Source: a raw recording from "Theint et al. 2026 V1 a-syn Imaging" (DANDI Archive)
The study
Lewy body dementias involve alpha-synuclein aggregates in cortical neurons and impaired visual perception. The authors injected primary visual cortex (V1) of Thy1-jRGECO1a mice with alpha-synuclein pre-formed fibrils, which seed aggregates, or a control solution, and imaged the awake mice through a cranial window over the following months.

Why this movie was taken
It is one of many recordings of spontaneous or grating-evoked activity. Here the head-fixed mouse faces a black screen, 1 month after injection; the file does not say which injection it got. Two-photon imaging, upper layers of V1. jRGECO1a brightens in neurons and their processes when they fire; it does not report aggregates. Left: fluorescence. Right: rise above each pixel's baseline (30th percentile in this clip), black 0% to white +88%; faint flickering grain is photon noise. The clip covers 59.6 s in 150 frames, 0.4 s apart, each averaging 4 raw frames (10 per s), so faster changes are blurred. Frames are rigidly aligned, but motion in depth remains; bleaching is uncorrected. Pixels 1.1 µm; the picture may be rotated or mirrored. Excerpt not chosen for its content; it may be uneventful.

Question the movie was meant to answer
How active are V1 neurons without a visual stimulus at this time after injection, which cells brighten, and when?

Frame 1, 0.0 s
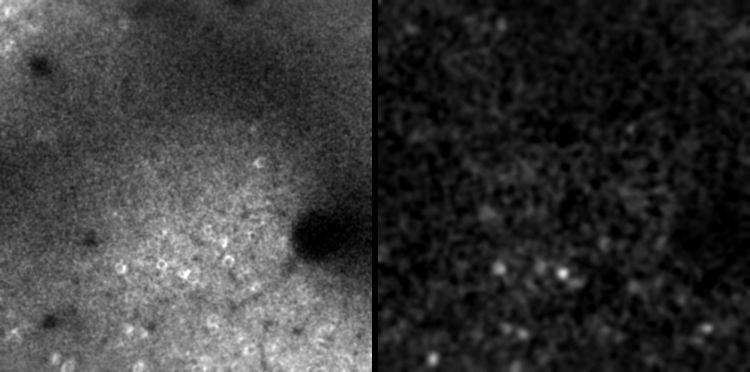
Upper-layer V1 begins with only a handful of neurons clearly active, on top of a modest swell of the neuropil, which sits about 8-10% above its usual level across the field. The labelled cells are probably mostly layer 2/3 pyramidal neurons, since expression in Thy1-jRGECO1a lines is mainly in glutamatergic pyramidal cells (PMC6181368). Many somata appear as rings because jRGECO1a fills the cytoplasm and is largely kept out of the nucleus; the haze between them is unresolved dendrites and axons. The large unlabelled gap beside the cell cluster is probably a blood vessel, and the dim zone on the far side of the field may be shadowed by surface vessels, so silence there is weak evidence of inactivity.

When these neurons spike, calcium enters through voltage-gated channels and binds the sensor. In V1 of such mice the signal halves in roughly 0.11-0.18 s (PMC6181368, anaesthetised), so a single burst can fade almost completely from one 0.4 s frame to the next, and a rise held over several frames implies continued spiking. With only a black screen ahead, firing should come mainly from recurrent cortical input, ongoing thalamic drive and arousal or movement. The experiment asks whether seeded alpha-synuclein alters that activity, though this animal's injection is unknown.

One soma in the cluster is now well above baseline, a nearby cell less so, and a few others toward the near edge are modestly raised. They may have fired just before the clip began; a single frame cannot show whether they are rising or decaying.

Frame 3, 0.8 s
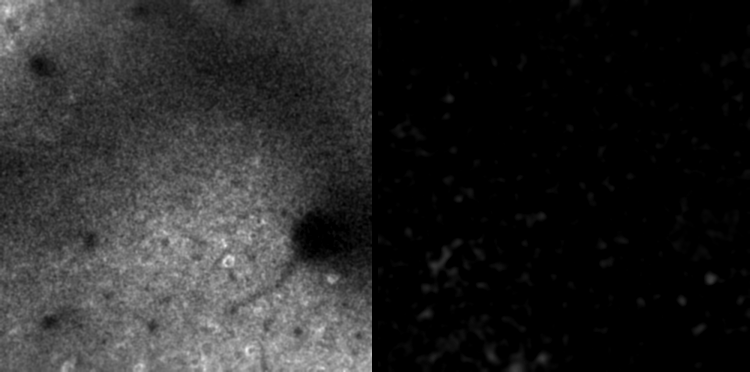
The opening activity dies away: the raised neurons stop firing and the summed dendritic and axonal signal falls over the whole field, probably as shared input drops. The brightest cluster soma falls from about 70% above baseline to about 20% within 0.4 s and to nothing by 0.8 s, as expected for a sensor that halves in well under 0.2 s. The neuropil sinks from about +10% to slightly below its usual level.

The cells that fade also lose their outlines, but resting jRGECO1a is dim, so most silent somata here barely stand out from the haze. Blood vessels and ring-shaped somata keep the same pattern from 0.0 to 0.4 s, when most of the loss occurs, so defocus is a poor explanation for it; at most a slight axial shift follows by 0.8 s. One ring-shaped soma stays visible throughout.

A soma beside and below the large vessel brightens at 0.4 s and is gone at 0.8 s, which fits a brief spike burst followed by calcium extrusion and buffering.

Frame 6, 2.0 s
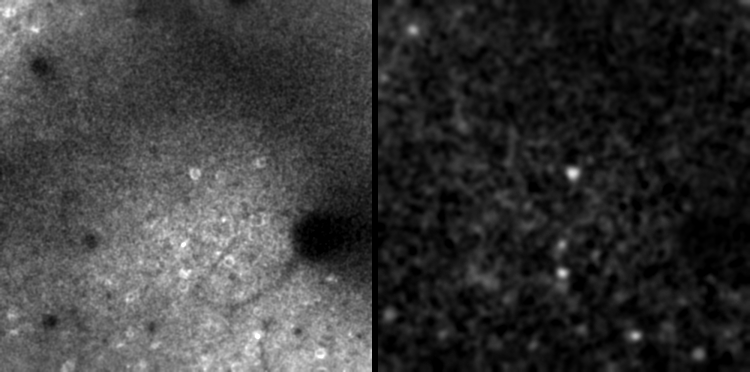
Activity in this patch of V1 recovers, with a few neurons firing while the neuropil rises over the whole field, from about 4% above its usual level at 1.6 s to 10% at 2.0 s. The breadth of the rise fits many small dendritic and axonal signals adding up, perhaps from a shared increase in cortical input or arousal.

One soma toward the near edge is up at 1.6 s and still up at 2.0 s, so it probably keeps spiking. Two neighbours raised at 1.6 s have faded by 2.0 s, while a soma beyond the cluster and another within it become strong only then, so the cells do not peak together. The cluster soma is the same one that was bright at 0.0 s, so it has switched off and on again within two seconds.

Another ring-shaped soma becomes visible with little rise above its baseline, as a resting cell would. The small vessel keeps its contrast and the tissue pattern changes only slightly, so refocusing probably adds little to the late rises.

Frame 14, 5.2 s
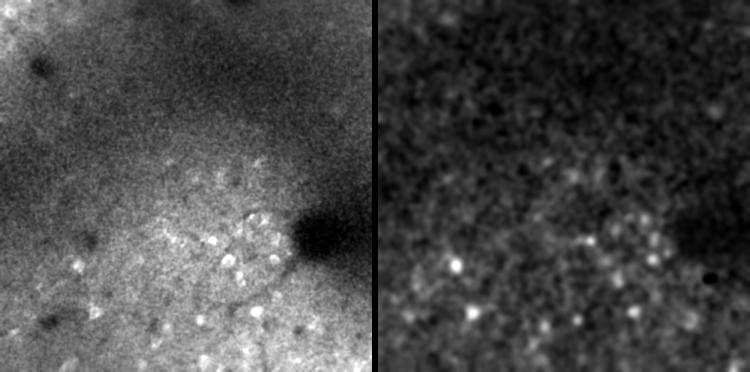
V1 passes through several neuropil swells with few active somata and then enters a broad activation, probably a spontaneous rise in recurrent input or arousal. Firing in the cells raised at 2.0 s ends by 3.2 s, the cluster soma having stayed up until 2.8 s. The neuropil does not fall silent with them: it is still about 8% above its usual level at 3.2 s and 13% at 3.6 s, and reaches its low only at 4.4 s.

One soma in the cluster rises first, at 4.0 s, and is held through 4.8 s, when others join beyond the cluster, beside the large vessel and farther out. The tissue pattern is still that of the preceding seconds, so these rises are credible firing. The staggered recruitment suggests a spreading ensemble, though not who drives whom.

By 5.2 s about ten somata are up and the neuropil is near +19%. Two cells carry over from 4.8 s, while the first soma loses most of its signal, as it would if spiking stopped. The imaging plane is now starting to move, as the ring soma begins to fill in, so some newly bright cells may be partly brought into view.

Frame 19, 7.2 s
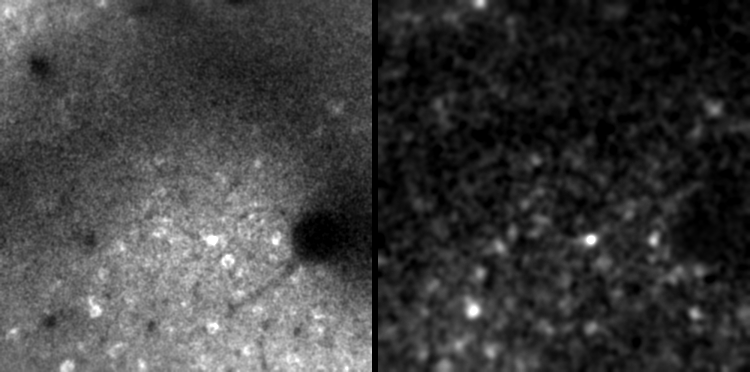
The activation reaches its peak at 5.6 s and stays broad, so this is a sustained population event and not a short burst. The neuropil climbs to about 22% above its usual level, including in the dim far zone, with some 18 somata raised at once. By 7.2 s it has fallen to about 12% as shared input wanes, yet more than ten somata are still up.

One cluster soma stays strongly raised in every frame. Because the sensor decays quickly, that persistence implies continued spiking, unless the cell has simply been carried into focus. One toward the near edge, opposite the large vessel, rises and falls within the event, which refocusing would not do. Another near-edge soma, bright at 5.2-5.6 s, drops toward baseline, while beyond the cluster one cell fades and a neighbour is strong at 6.8 s, so activity passes between cells.

The plane is displaced throughout: the ring-shaped soma's nucleus fills in, most at 6.0 s. Movement could both shift the brain by a few micrometres (PMC7318612) and accompany arousal, but nothing here reports movement, and cells raised for the first time may include some that refocusing revealed.

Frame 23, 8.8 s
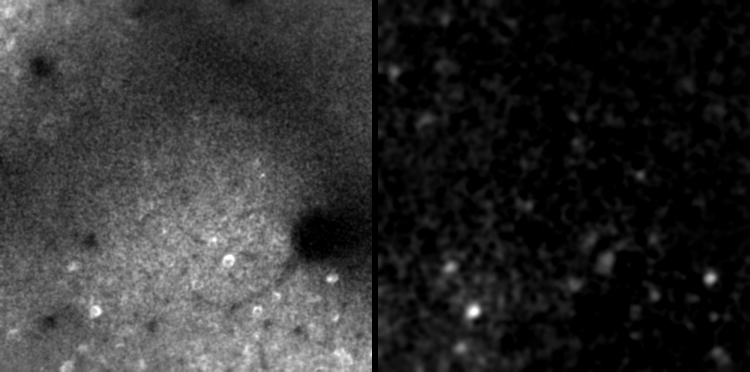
The population event winds down: shared input probably wanes while a few neurons stay active or join in. The persistent cluster soma stays about 80% above baseline until 8.0 s, then halves in each 0.4 s frame to about 20% by 8.8 s. That is slower than the sensor's own decay, so its spiking probably tapers off. Another soma toward the near edge, strong at 8.0-8.4 s, loses nearly all its rise by 8.8 s but keeps a ring outline, favouring real decay.

The near-edge soma opposite the large vessel drops to about 40% at 7.6 s and is strongly raised again at 8.0-8.8 s. The displaced plane changes little over these frames, so a second burst is the simplest explanation.

As these change, a soma below the large vessel switches on at 8.4 s and stays up at 8.8 s, and another across the field rises modestly. The neuropil sinks from about 12% above its usual level to 3%, with a partial rebound at 8.0 s.

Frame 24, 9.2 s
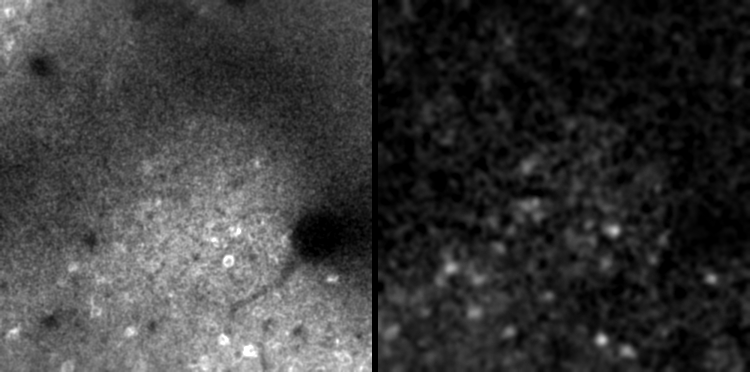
V1 swings back up within 0.4 s, with the neuropil rising from about 3% to 10% above its usual level, strongest around the cluster, as a new set of neurons fires. A cluster soma and two near-edge somata become strongly raised, probably because shared recurrent input or arousal has climbed again.

The imaging plane returns most of the way to where it sat early in the clip: the ring-shaped soma regains a thin wall and a dark nucleus. That return is unlikely to create these rises, because each cell's baseline is set mainly in this usual plane, so a silent cell brought back into it would show little increase.

The soma that was brightest at 8.8 s, on the side opposite the large vessel, falls to about half and keeps a faint ring, so fading calcium explains it, with some defocus possible. The soma below the large vessel weakens slightly. The raised cluster soma is a different cell from the persistent one of the preceding seconds, which stays low.

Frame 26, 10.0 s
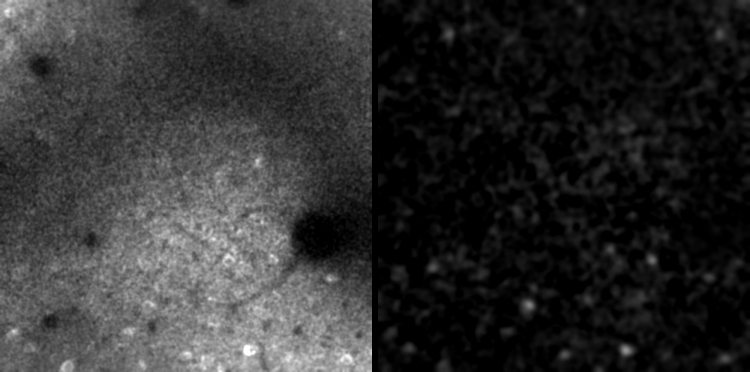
V1 peaks briefly at 9.6 s and quiets within the next 0.4 s, as a short pulse of shared input probably comes and goes. A soma beside the large vessel and several toward the near edge fire strongly, while the neuropil reaches about 11% above its usual level and then falls to under 4%.

The tissue pattern is close to its usual plane in these frames and hardly changes, so the rises and falls are mostly activity. The cluster soma and one of the two near-edge cells raised at 9.2 s halve at 9.6 s and are near baseline at 10.0 s, as expected when spiking stops and the fast sensor empties. The soma beside the vessel keeps a resting outline as its rise collapses to about a third.

The other near-edge soma seen at 9.2 s about doubles its rise at 9.6 s, then halves but stays raised, suggesting a longer train of spikes. Neuropil falls broadly with these cells, so the quieting is shared and not confined to a few somata.

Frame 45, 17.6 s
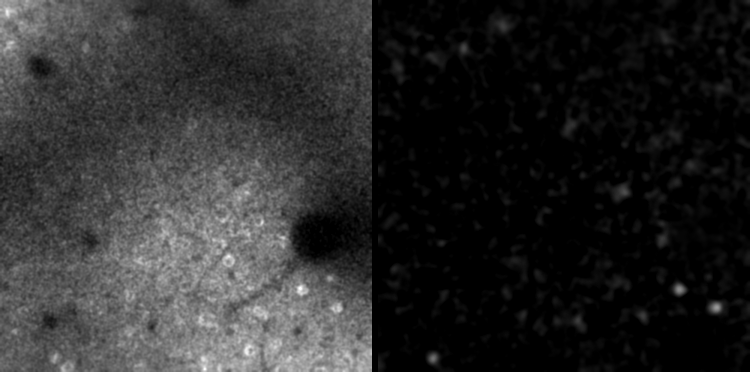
V1 settles into sparse activity, with brief firing passing among different neurons over a nearly flat neuropil. The near-edge soma raised at 10.0 s is back near baseline by 11.2 s, so its spiking stopped. The neuropil mostly stays within about 4% of its usual level, with one modest swell at 14.4-15.2 s that is strongest in the far corner, where a soma also fires, so this input seems local to part of the patch. By 17.6 s the neuropil is at baseline.

The strongest cell is a soma at the near corner opposite the large vessel: it fires at 14.8 s and again, more strongly, at 16.8-17.2 s, then falls by 17.6 s. Two somata below the large vessel rise beside this: one creeps up from 15.2 to 17.6 s, the other jumps up at 16.8 s and is held, which implies repeated spiking. A soma below the cluster peaks at 16.4 s and fades by 17.6 s.

These cells strengthen while neuropil falls, so local spiking need not follow the summed input. The imaging plane is steady after about 10 s, so changes here are mostly activity.

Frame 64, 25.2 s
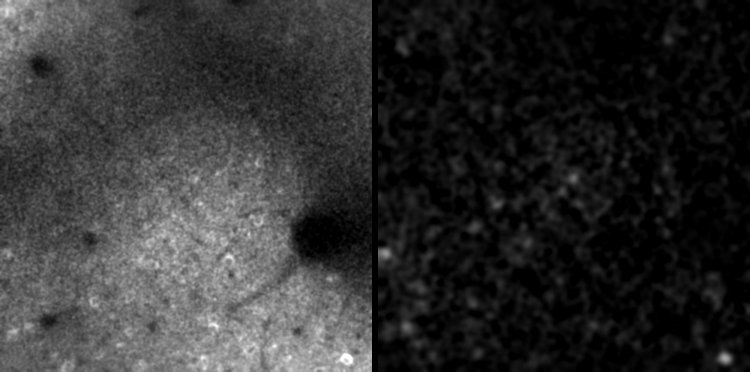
V1 keeps cycling through brief activations of different small groups of neurons, with no cell in view clearly active throughout. At 18.8 s neuropil rises broadly to about 8% above its usual level, most clearly around and beyond the cluster, while a soma there, another beside the large vessel and one near the edge brighten. A shared swell of cortical input or arousal could drive this; the neuropil then ebbs by 20.0 s, as a single soma at the cluster's outer side becomes the strongest cell. At 20.4 s the soma beside the vessel and one below the cluster fire strongly over almost flat neuropil.

By 21.6 s these have faded, and a soma at the near corner on the vessel side, a dim ring at 20.8 s, is strongly raised. At 22.4 s the outer cluster soma fires again with one below the large vessel and one at the opposite near edge; the last two stay up for over a second, which implies continued spiking, and are nearly back by 24.0 s.

The corner soma is bright again from 24.4 to 25.2 s. The plane is steady, so this is probably another burst, with only the dim resting cell between.

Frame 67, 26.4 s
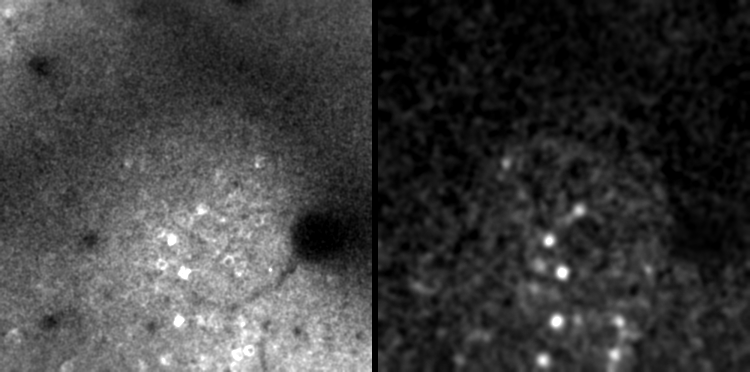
V1 swings from a lull into a clustered activation, probably a brief rise in shared recurrent input or arousal recruiting several neurons together. At 25.6 s the neuropil is at its lowest of this interval, and the corner soma falls to a dim ring as one below the large vessel brightens. So fast a loss with the outline kept is what the quick sensor should show once spiking stops. The soma below the vessel weakens at 26.0 s, when only modest rises mark the cluster and near edge.

By 26.4 s about ten somata in the cluster and toward the near edge are strongly raised, several of them filled, and the neuropil rises to about 15% around them but only 2-5% in the far zones, so the drive is local to this part of the patch. The ring-shaped soma, vessels and tissue pattern match the preceding seconds, so refocusing is a poor explanation and a synchronous burst is likely. Some neighbouring rings brighten only modestly, as weakly driven cells would, and the soma below the vessel has faded.

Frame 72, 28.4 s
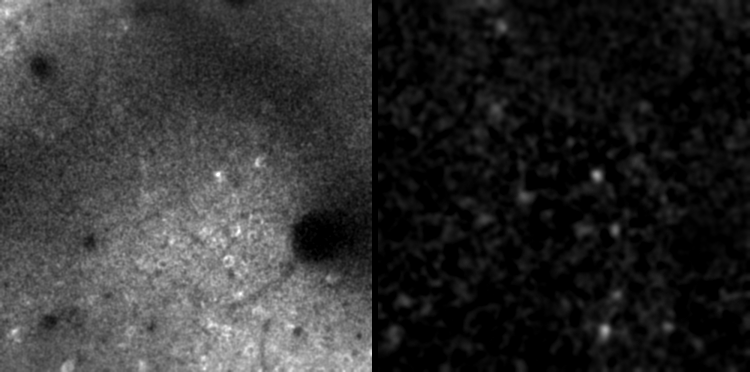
The clustered activation breaks up quickly, and activity passes to other groups as shared input falls and then returns more widely. At 26.8 s most of the cluster somata are much dimmer, and one bright, filled cell has become a dim ring. The surviving ring supports the earlier view that it fired, and a fall this steep is within the sensor's normal decay.

Meanwhile a near-edge soma below the large vessel becomes very bright and stays raised at 27.2 s, fitting continued spiking; a neighbour joins, and both have faded markedly by 27.6 s. Neuropil then swells at 27.6-28.0 s to about 14% above its usual level over the whole field, far zones included, unlike the local burst at 26.4 s. An elongated signal at the cluster's outer side could be a soma with a dendrite, and a soma at the far edge peaks with it. The plane moves slightly in these frames, in the same sense as at 5.6 s but less.

A soma beyond the cluster peaks at 28.0 s and weakens by 28.4 s, still in view, so calcium is probably clearing. Neuropil falls to about 4% in that same 0.4 s while the tissue pattern holds, suggesting waning network input.

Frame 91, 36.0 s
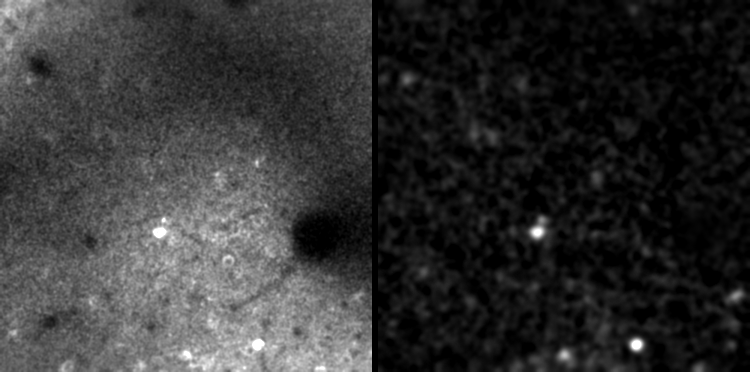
V1 sinks into a long quiet stretch, then reactivates in one brief pulse. Neuropil is near baseline at 30.8 s, swells modestly at 31.6-32.0 s as a soma beyond the cluster's outer side rises and stays up to 32.8 s, then falls to slightly below its usual level at 34.0 and 34.8 s. Shared input has probably waned, yet isolated cells still rise: one near the near corner at 33.6-34.0 s, then another at the near edge at 34.8 s, which is only a faint outline by 36.0 s, fitting calcium clearance.

At 35.6 s the neuropil jumps to about 9% above its usual level across the field, and two filled somata are very bright, one beyond the cluster and one at its outer side. By 36.0 s the first has mostly faded, the outer one is still bright and a near-edge soma has joined it, while neuropil is already falling. The ring-shaped soma and small vessel remain visible and the tissue pattern barely changes, so these are probably spike bursts in overlapping succession. The small signal beside the outer soma could be its proximal dendrite or a neighbouring cell.

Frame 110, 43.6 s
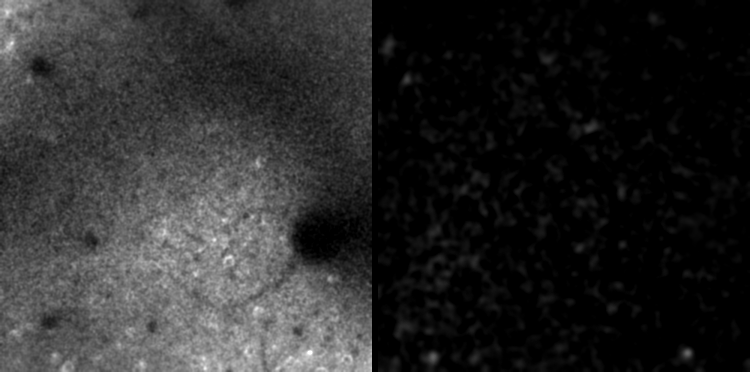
V1 passes through two swells of shared activity, peaking at 38.4 and 42.4 s, and ends nearly silent. Recurrent input or arousal probably rises and falls. The outer soma bright at 36.0 s is back near baseline by 37.2 s and the near-edge one has faded, when a soma beside the large vessel and two others in the cluster are raised against low neuropil, again showing that local spiking need not follow the summed input.

At 38.0-38.4 s part of the group from 26.4 s fires together again: an inner cell at the cluster's outer side, one below the cluster and another toward the near edge. Repeated co-activation in the same plane suggests a recurring ensemble, as described for spontaneous layer 2/3 activity in other mice (PMC8376248), though two events are few.

The inner cell's neighbour, bright at 36.0 s, fires alone at 40.0 s, and the inner cell returns weakly at 41.2 s. With the plane steady, these are probably separate bursts. The 42.4 s swell recruits other somata, only modestly.

The quiet at 43.6 s is probably real: the ring-shaped soma, small vessel and several near-edge rings remain visible, yet almost none rises above baseline and neuropil is flat.

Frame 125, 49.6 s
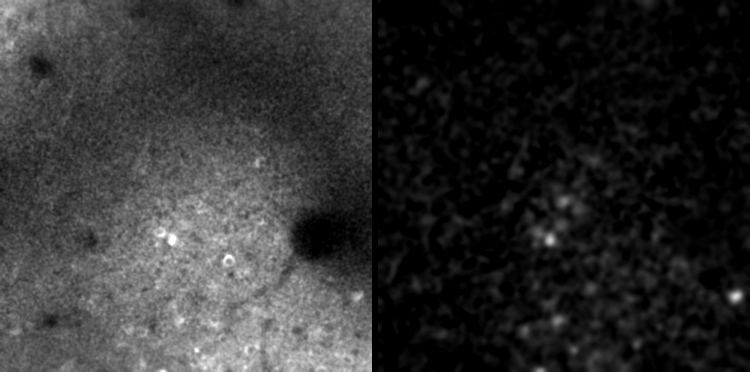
V1 builds through another modest swell, drops into its deepest lull so far, then reactivates, probably as shared cortical input or arousal rises, collapses and rises again. From 44.8 to 46.0 s neuropil gradually rises to about 5% above its usual level, while a lone far-corner soma brightens at 45.6 s; it dips sharply at 47.2 s and partly recovers. A soma along the small vessel is raised at 46.4 and 47.6 s, when several cluster cells join. Near the near corner on the vessel side, one cell goes from a ring to bright, then back to a dim ring by 48.8 s: good evidence of a spike burst and calcium clearance.

At 48.8 s almost everything is at or below baseline although the ring-shaped soma and small vessel remain clear, so the quiet is probably real. Only one soma below the large vessel stays faintly raised.

By 49.6 s a different soma below the vessel is very bright, and a cell at the cluster's outer side rises strongly beside a weaker neighbour, amid higher local neuropil. The tissue pattern is still the usual one, so these cells probably fired.

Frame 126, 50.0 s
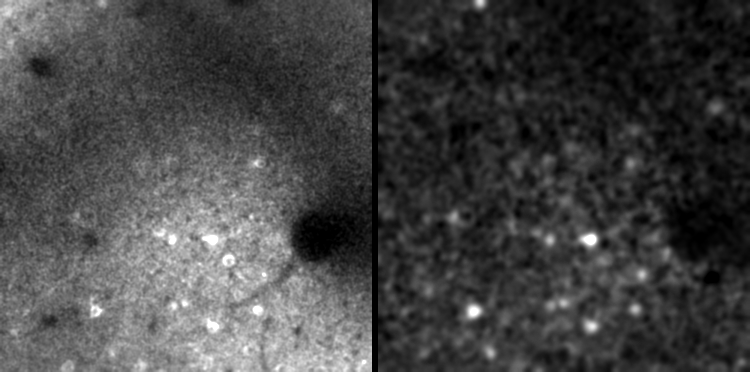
V1's reactivation broadens into a population event: neuropil jumps to about 17% above its usual level over most of the field and about a dozen neurons brighten together, probably because shared recurrent input or arousal is climbing. The rise reaches the dim far zone but spares the large vessel, so a uniform brightness offset is an unlikely cause.

Many of the same cells were raised in the large event at 5.6-7.2 s: the cluster soma beside the ring-shaped one, a soma toward the near corner opposite the vessel, one at the far edge and others. A recurring ensemble would explain this. So, in part, would the imaging plane, which has shifted in the same way as then, filling in the ring soma's nucleus and showing the same layer of cells.

The cluster soma goes from indistinct to filled and very bright within 0.4 s, while its neighbouring ring rises about 40%. The short taper on one side could be its proximal dendrite. Since the shift and the activation arrive in the same frame, a movement or arousal bout could underlie both, but nothing here reports behaviour.

The soma below the large vessel loses its rise and most of its outline; the outer cluster soma dims but stays visible, fitting partial calcium clearance.

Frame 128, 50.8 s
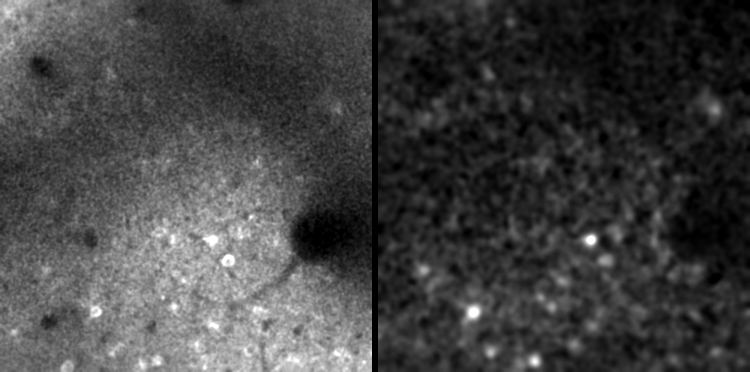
V1's population event holds: neuropil stays about 14-16% above its usual level at both 50.4 and 50.8 s, so shared input has not yet faded, while the active cells begin to change. The strong cluster soma remains very bright in all three frames. Because the sensor loses most of its signal in 0.4 s, that persistence means ongoing spiking, unless the shifted plane simply shows more of the cell. The taper on its side is visible again at 50.8 s, fitting a proximal dendrite.

The near-corner soma falls to about a third at 50.4 s, leaving a faint ring, and is fully bright again by 50.8 s. The plane stays displaced by a similar amount across these frames, so two bursts are a better explanation than depth motion.

A soma beyond the cluster strengthens at 50.4 s and fades by 50.8 s, as does a near-edge cell; both leave faint outlines, so calcium is probably clearing. Another near-edge soma strengthens through 50.8 s. The ring-shaped soma stays 40-50% up with its nucleus partly filled, which may be firing or refocusing.

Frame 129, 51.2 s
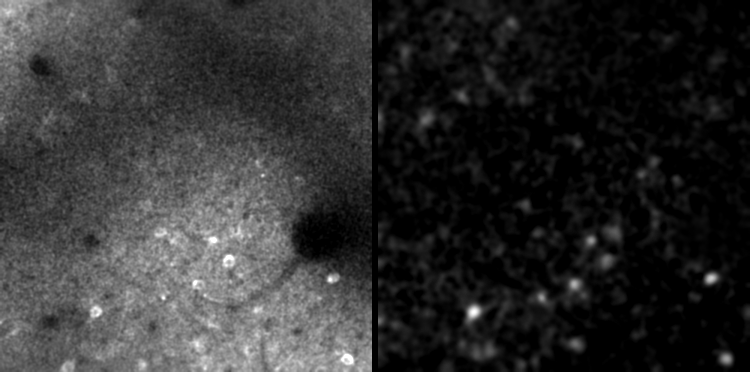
V1's population event ends abruptly as shared input probably collapses, leaving a handful of neurons raised above quiet tissue. Neuropil falls from about 15% to 3% above its usual level within 0.4 s, while the plane stays displaced as before and the ring-shaped soma and small vessel stay clear, so the drop is a real loss of summed dendritic and axonal activity.

The strong cluster soma loses about half its rise and its taper but remains visible, as expected if its spiking slows and calcium is extruded. The near-corner soma stays strongly raised, which for so fast a sensor means it is still spiking.

A soma below the large vessel, another toward the near edge and one beside the small vessel now stand out. The first goes from baseline to about 60% above it in one frame, with no matching change in the tissue, so these cells probably begin firing just as the shared signal drops. The near-edge cell bright at 50.8 s fades back into the haze, as a silent cell with dim resting sensor would.

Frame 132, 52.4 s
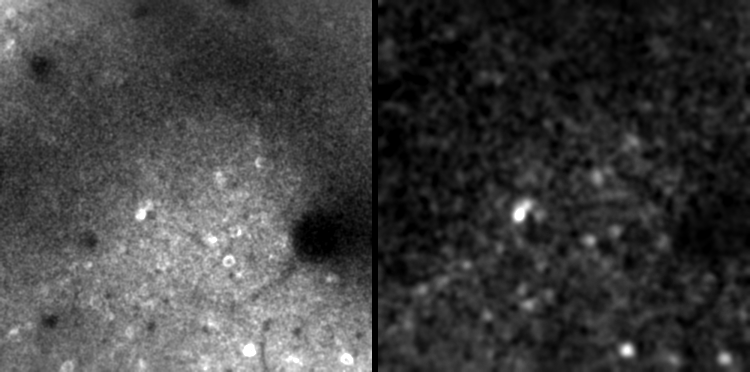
V1 reverses its quiet within about a second: neuropil sits near 3% above its usual level at 51.6 s, 8% at 52.0 s and 14% by 52.4 s while sparing the large vessel, probably as recurrent input or arousal climbs again. Two filled somata lead the recruitment, one beyond the cluster's outer side and one at the near edge. Both go from faint or absent to very bright within 0.4 s, probably spike bursts. The plane is moving back toward its usual position by 52.4 s, but each cell's baseline is set mainly there, so the return alone would not raise them.

The outer soma lights up joined to a smaller signal that was already raised at 52.0 s, either a neighbouring cell or a dendrite. This is a different pair from the one that took turns around 36-41 s, which lies nearer the cluster.

The strong cluster soma dims, rebrightens with its taper at 52.0 s, then weakens; the tissue pattern is unchanged between 51.6 and 52.0 s, so renewed spikes are likely. The near-corner soma falls by more than half at 51.6 s and fades on, as calcium clears.

